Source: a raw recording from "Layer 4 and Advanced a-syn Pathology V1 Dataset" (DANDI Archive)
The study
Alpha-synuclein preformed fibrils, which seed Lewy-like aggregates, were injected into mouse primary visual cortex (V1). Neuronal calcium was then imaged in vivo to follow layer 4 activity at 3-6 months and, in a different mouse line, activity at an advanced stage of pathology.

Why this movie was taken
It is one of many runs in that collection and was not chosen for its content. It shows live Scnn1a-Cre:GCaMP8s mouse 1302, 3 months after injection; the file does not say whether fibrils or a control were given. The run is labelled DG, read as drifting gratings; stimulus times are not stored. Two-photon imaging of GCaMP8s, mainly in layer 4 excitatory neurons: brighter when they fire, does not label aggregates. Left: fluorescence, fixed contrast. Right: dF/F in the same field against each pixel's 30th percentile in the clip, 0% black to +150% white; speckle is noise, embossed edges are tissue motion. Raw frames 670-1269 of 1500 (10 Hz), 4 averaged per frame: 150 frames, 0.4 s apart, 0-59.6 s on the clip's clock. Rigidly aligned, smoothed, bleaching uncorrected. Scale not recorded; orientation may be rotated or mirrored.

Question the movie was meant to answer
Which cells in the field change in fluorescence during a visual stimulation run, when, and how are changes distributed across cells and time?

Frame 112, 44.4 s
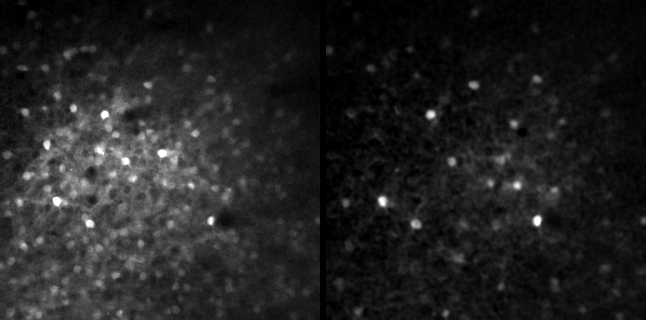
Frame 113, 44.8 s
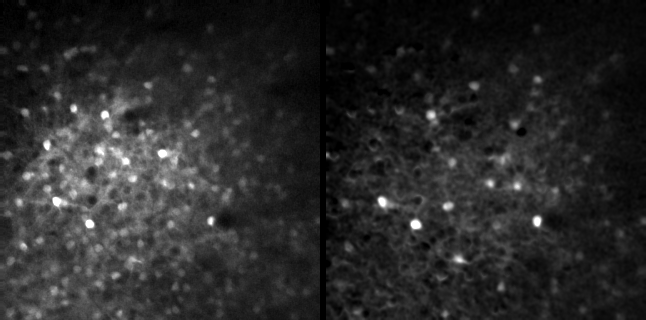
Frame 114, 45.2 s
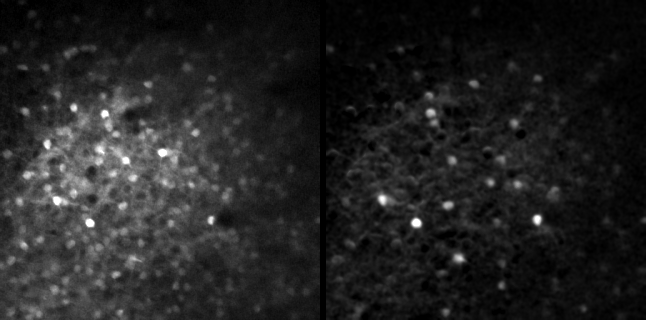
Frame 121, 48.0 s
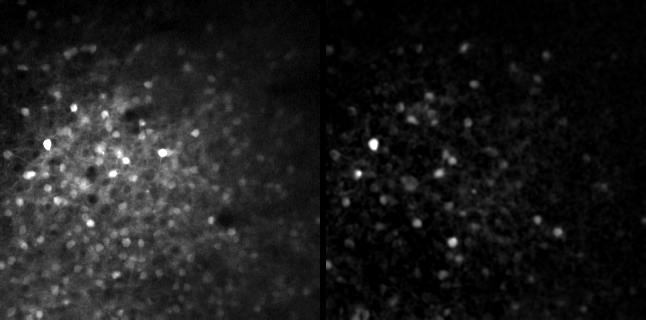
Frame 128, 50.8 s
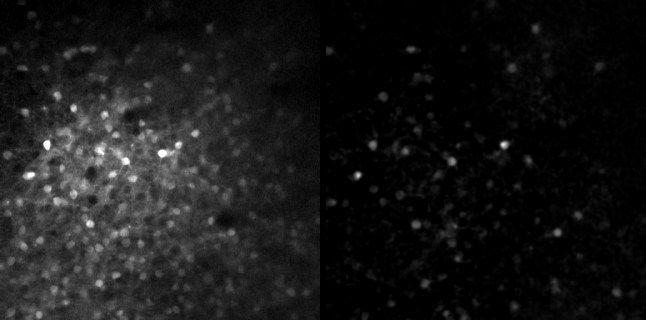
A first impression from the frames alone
A spread-out group of neurons seems to be recruited twice, about 13 s apart, in a similar order. Seen: around 42.0-44.8 s a top neuron and the upper-gap neuron are elevated first, the lower-gap neuron saturates by 43.6 s, and the lower-left neuron saturates at 44.8 s. Around 55.6-57.6 s the same four positions are active again. The top and upper-gap cells are strong by 55.6-56.0 s, the lower-gap cell peaks near 56.8 s, and the lower-left cell rises from about 57.6 s. My notes treated these as separate bouts. Established: cortical ensembles can recur when a stimulus repeats and also spontaneously. Inference: this could be one ensemble re-engaged by a repeated grating or by ongoing activity. Both episodes overlap depth-shift signs (44.8 s and 55.6-56.0 s), so a return to the same plane could favour the same cells. The group was also chosen after the fact.

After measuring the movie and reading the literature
Four neurons active twice; ordered group not shown
In one mouse visual cortex recording, four hand-picked neurons (4 of 4) brightened strongly twice about 13 seconds apart, but with those four removed the overlap between the two bouts is within chance, and the firing order is not kept across the 10 cells active in both.

Three limits come first. The decisive test, 10 Hz traces over the whole run with stimulus times, cannot be run on this clip. The order test came out against the claim. And the evidence for a shared group rests on the same four cells that suggested it.

What is seen: 4 of 4 named neurons in one layer 4-targeted V1 field show a large calcium rise at 41.6-44.2 s and another at 55.4-57.4 s, 0.75 to 1.81 dF/F after neuropil subtraction. The top and upper-gap cells lead together and the lower-left cell is last both times. The lower-gap cell's delay shrinks from about 1.4 s to one frame.

Could processing have made this? Averaging four raw frames blurs onsets to 0.4 s, so fine order is beyond reach; the display ceiling clips two cells; and a 60 s excerpt allows only two occurrences. None of these creates two separate rises. A return to the same depth is unlikely: non-active structure is no more alike between the bouts than with the gap. Structure components fitted outside the bouts predict at most 0.40 dF/F, though a whole-clip fit leaves as little as 0.33 for the lower-left cell.

Order fails. Among 10 cells active in both windows, 19 of 45 pairs keep their order (Kendall -0.16, p 0.60); the four alone give p 0.33.

Membership is uncertain. Ten shared cells exceed a null preserving cell and frame event counts (about 4.9, p about 0.01), but without the four, 6 are shared against 3.9 expected (p 0.21). After searching all window pairs, the bouts are unremarkable at thresholds 0.2-0.4 (global p 0.64-0.89). Against my reading, for strong events they are the clip's best pair, with global p 0.08 and 0.037, uncorrected for the thresholds tried. Real co-recruitment of a few strong cells therefore stays open.

Cause is untested. Neuropil has a local peak near 4.0 s in five of five grating runs, above chance in three and not in the one spontaneous run, perhaps the trial cycle (inference). It is below threshold in this movie. The two leading cells fire at nearly opposite phases in the two bouts, while the lower-gap cell and a neighbour are nearer to locked. A repeated grating is neither shown nor excluded.

I conclude that the two rises are real, the ordered group is not shown, and the likeliest account is ordinary re-use of a few active cells. Recurring V1 ensembles are known (PMC8376248, opened). No paper using this dataset was found and treatment is unknown, so nothing here bears on fibril pathology.

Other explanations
(1) Genuine co-recruitment of these few strong cells, without fixed order (about 20%): strong-event result above (p 0.08, 0.037); only two occurrences. (2) Same grating shown again, as a cause of either reading (about 30%, overlapping). For: neuropil has a local peak near 4.0 s in 5 of 5 grating clips, above the permutation 95% level in 3 of 5, below it in 1 of 1 spontaneous clip; run-clock phases R 0.79, approximate p 0.04. In other grating clips other periods are as strong or stronger in 4 of 5. Against: in this movie the 4 s peak is below threshold (0.88); A and B fire at cycle phases 0.7 and 2.5 s in the two bouts, D at 3.2 and 0.5 s; C (2.2, 2.9 s) and E (2.0, 2.8 s) are closer, which favours locking for those two. Untestable without stimulus times; a longer or irregular stimulus is not excluded. (3) Return to the same plane (about 5%). Against: non-active structure correlates 0.964 between bouts, 0.961 and 0.969 with the gap; main plane change about 19.6-27 s; A and B rise at 41.7 s, before the 44.8 s disturbance. Components and shifts fitted outside the bouts predict at most 0.40 dF/F; held-out residual peaks 0.39-1.50. For it: a fit to the whole clip explains 40-63% of the four traces and leaves 0.33-1.13, so D's and B's second rises are the least secure. (4) Neuropil bleed (under 5%): peaks survive correction. (5) Stereotyped sequence (about 5%). (6) Fibril effect: untestable, treatment unknown.

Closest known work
Nearest opened: PMC8376248 (passages), Long-term stability of cortical ensembles, mouse V1 layer 2/3; coactive groups recur in spontaneous and grating-evoked activity, tested against circular-shift surrogates. Same: V1 cells re-recruited together. Differs: layer 2/3, 50 presentations, known stimulus times, membership rather than order. What is left as new here: only that four layer 4-targeted cells did so twice in one clip; no new principle. PMC6971207 (opened, passages): layer 4 Scnn1a-Cre imaging with gratings, cell and neuropil responses to repeats; no ordered groups in the passages read. PMC4338011 (abstract): V1 ensemble patterns awake and anaesthetised. PMC8643497 (abstract): cortical circuit dysfunction after striatal fibril seeding. PMC9616807 (abstract): recurrent circuits produce spurious sequences.

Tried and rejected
Onset periodicity in the main movie: no period beat the permutation 95% level; its neuropil peak at 10.7 s (1.72 of null) was not used because slow drift and the high-pass filter shape it. Cell (56,200), upper of the lower-left pair: active about 41-47 s, silent in bout 2, so not the intended cell. First report said the overlap was stable across thresholds and that greater overlap lay elsewhere; a check shows the overlap depends on the four cells, and that at thresholds 0.5-0.6 the bouts themselves are the best pair. Planted control: a 20-cell repeat in shuffled data was found at the right windows; weaker, four-cell repeats were not planted, so sensitivity to them is unknown.

